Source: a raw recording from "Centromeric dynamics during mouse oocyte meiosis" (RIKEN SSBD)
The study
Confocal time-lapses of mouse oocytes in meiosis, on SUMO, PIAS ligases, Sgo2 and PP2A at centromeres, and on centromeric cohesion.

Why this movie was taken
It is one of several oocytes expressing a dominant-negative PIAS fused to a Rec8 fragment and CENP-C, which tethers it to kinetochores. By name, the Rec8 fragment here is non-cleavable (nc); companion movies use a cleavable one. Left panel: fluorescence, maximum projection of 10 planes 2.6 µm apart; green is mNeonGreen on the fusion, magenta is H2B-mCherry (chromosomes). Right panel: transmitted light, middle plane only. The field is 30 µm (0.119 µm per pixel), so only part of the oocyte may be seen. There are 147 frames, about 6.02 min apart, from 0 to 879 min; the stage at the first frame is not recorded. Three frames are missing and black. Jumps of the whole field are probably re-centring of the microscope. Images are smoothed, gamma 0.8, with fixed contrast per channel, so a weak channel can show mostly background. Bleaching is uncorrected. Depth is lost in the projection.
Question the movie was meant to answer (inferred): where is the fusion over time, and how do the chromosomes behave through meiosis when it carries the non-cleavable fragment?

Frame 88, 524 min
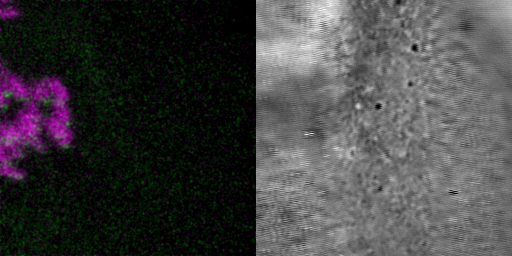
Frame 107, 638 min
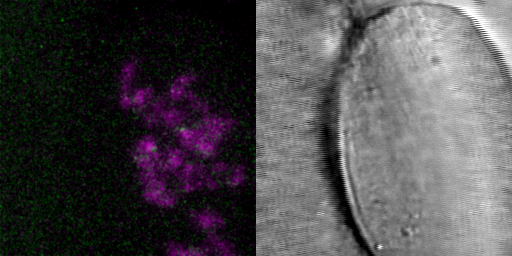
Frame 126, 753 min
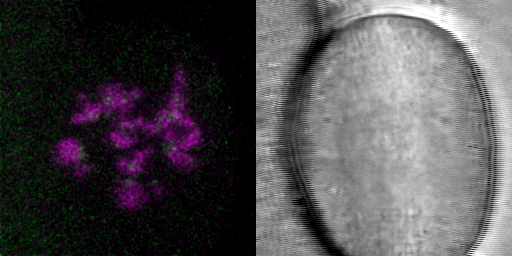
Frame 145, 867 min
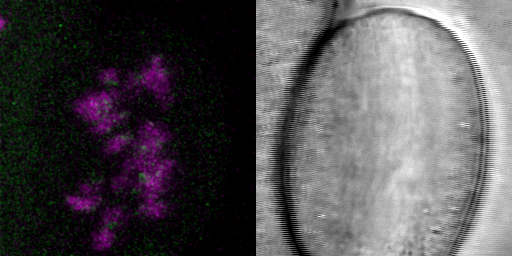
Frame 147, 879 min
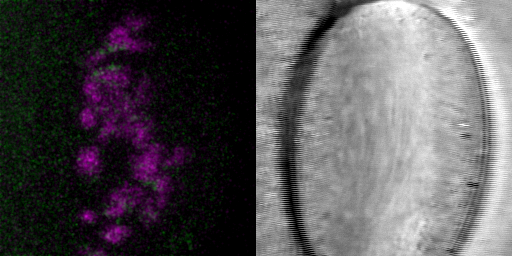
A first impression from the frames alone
Polar-body outline, chromosome arrangement and spindle-like streaks change together and return to an earlier state. Seen: around 698-722 min the compartment is so long that its lower end lies outside the field, and the chromosomes form a long column; streaks were noted at about 662-704 min. At about 777-831 min the outline closes at 28-29 µm, the chromosomes lie compactly or crosswise, and no streaks are evident. At 867-879 min the outline runs out of the field again, the column returns and the streaks are clearest. Width stays near 22-23 µm throughout. The earlier notes treat the array as intermittent, but the linked outline suggests two other readings. Inference A: an ovoid compartment with a lasting longitudinal microtubule array tips in and out of the image plane, so array and alignment only seem to come and go. Inference B: a spindle-like array repeatedly elongates and deforms the small cell. A suggests a more persistent array than the notes allow; B would be a little-explored mechanical behaviour of a polar body.

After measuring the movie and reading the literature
Presumed polar body shortens as its chromosomes rearrange
In one mouse oocyte, the small cell thought to be the first polar body looks long with its chromosomes strung along it, then shorter with them lying crosswise, then partly long again, but this movie cannot tell whether the cell changes shape or merely tips over.

What cannot be tested comes first. The movie gives one transmitted plane and a projection of chromosomes, with no microtubule label. True length, tilt and the cause of any shape change are therefore out of reach, and the one available test of fixed-volume deformation gave conflicting answers.

From about 620 min a small, granule-poor ovoid beside the oocyte comes into view and contains the tracked chromosomes. It is presumably the first polar body; its extrusion was not in the field.

The clearest event is in its chromosomes. They are strung along the compartment in 7 of 7 frames at 704-740 min, never in 15 frames at 759-843 min, when they lie crosswise, and again in 4 of 4 frames at 855-879 min. This holds at four intensity thresholds. Over the same period the projected outline goes from about 38.9 to 31.4 and back to 35.0 µm. The long values are extrapolated past the field edge, with a worst hold-out error of 3.5 µm, and the return is partial. Only slow trends agree: changes from frame to frame do not correlate significantly (rho 0.22-0.23). At 638-668 min a column was present in a 33.5 µm outline, so the link is loose. This is one excursion in one cell.

The claimed link to streaks fails. Streaks are real in some frames, scoring well above ooplasm in the same strip, but strong in only 8 of 40: 3 of 7 long-state, 0 of 15 short-state and 1 of 4 late frames. They fade while the outline is still longest and do not follow its length (rho 0.19). Scan jitter blurs all but the middle of each line, so missing streaks mean little.

Neither inference is established. A rigid tilt of everything (A) would leave a chromosome spread of at least 5.2 µm, against 3.4 measured, and would not widen the cloud crosswise as seen. Yet the body does move: its in-plane axis turns and wall fringes come and go. Elongation (B) has support from the dark rim, by which width rises as length falls at near-constant volume. The innermost wall edge contradicts this: width does not follow length (rho -0.10) and the volume measure falls. I therefore put tilt or roll with separate chromosome rearrangement at 0.40, genuine shape change of any cause at 0.32, and microtubule-driven elongation at 0.10.

No companion movie (0 of 5 opened) shows a measurable polar-body outline. The likely source paper is known only from a citation. The nearest paper opened shows tubulin in fixed polar bodies; the time course is what remains new, and ten searches are weak evidence of absence.

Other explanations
(1) Reader's A, rigid tilt of compartment, array and column together: 0.12. For: constant inner-edge width, in-plane turning, streaks in 0 of 15 short frames. Against: lengthwise spread falls too far and transverse rises; streaks already weak in frames 121-124 with the outline long. A roll about two axes of a flattened cloud is not excluded. 
(2) Reader's B, microtubule array lengthens the cell: 0.10, within the 0.32 for shape change. For: streaks at 692-716 min during lengthening, and at 879 min. Against: one excursion, streak-length rho 0.19, volume proxy not conserved by inner edge, no tubulin or drug. Cortical contraction, squeezing by oocyte or zona, and rounding share the remainder. 
(3) Focus change alone from re-centring: 0.08. For: a single transmitted plane while tracking follows the chromosomes. Against: a lower section of an ovoid should be narrower as well as shorter, yet neither width measure falls from long to short; it cannot reorder chromosomes in a projection. It may explain loss of streaks. 
(4) Projection, cropping or scan artefact: 0.08. Projection could turn depth rearrangement into an apparent change in spread. Cropping makes long lengths extrapolations and truncates the long column (so its spread is, if anything, underestimated). Scan jitter is 4-5 times greater outside the central strip, so streaks can be seen only there. Against a pure artefact: hold-out fits, four thresholds, and ooplasm scoring about 1 in the same strip.

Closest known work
Nearest opened: PMC4963123 (passages), fixed mouse oocytes with beta-tubulin and RGS2 in spindles and polar bodies. Same: microtubule protein in the first polar body. Differs: no time course, outline or chromosome rearrangement; that time course is what is left as new here. 
PMC1993828 (opened, passages): an elongating microtubule bundle deforms the fission yeast nucleus. Same: principle of B. Differs: yeast nucleus, bundle demonstrated. 
PMC8962687 (opened, passages): large polar bodies after LRRK2 loss. Same: polar-body size. Differs: no later shape change. 
PMC12436617 (opened, passages): separase and cohesion in mouse oocytes; used for the source citation and timing only. 
PMC3179692 and PMC10569601 (abstracts only): forces of spindle and cortex during polar body extrusion (mouse, C. elegans). Differ: extrusion, not behaviour afterwards.

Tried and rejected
Including border points underestimated cropped lengths, so they were dropped; a RANSAC version gave no output. Constant-volume deformation, which I first favoured from the dark rim, is not supported by the innermost edge, which is itself a noisy single-profile measure. Strict link of streaks to outline: rejected. Frame-by-frame coupling: not shown. Rigid tilt of everything together: disfavoured. Focus alone: disfavoured by width. The long and short windows were chosen after seeing the series, so the 7/7 against 0/15 split is descriptive, not a significance test; frames within one cell are not independent.

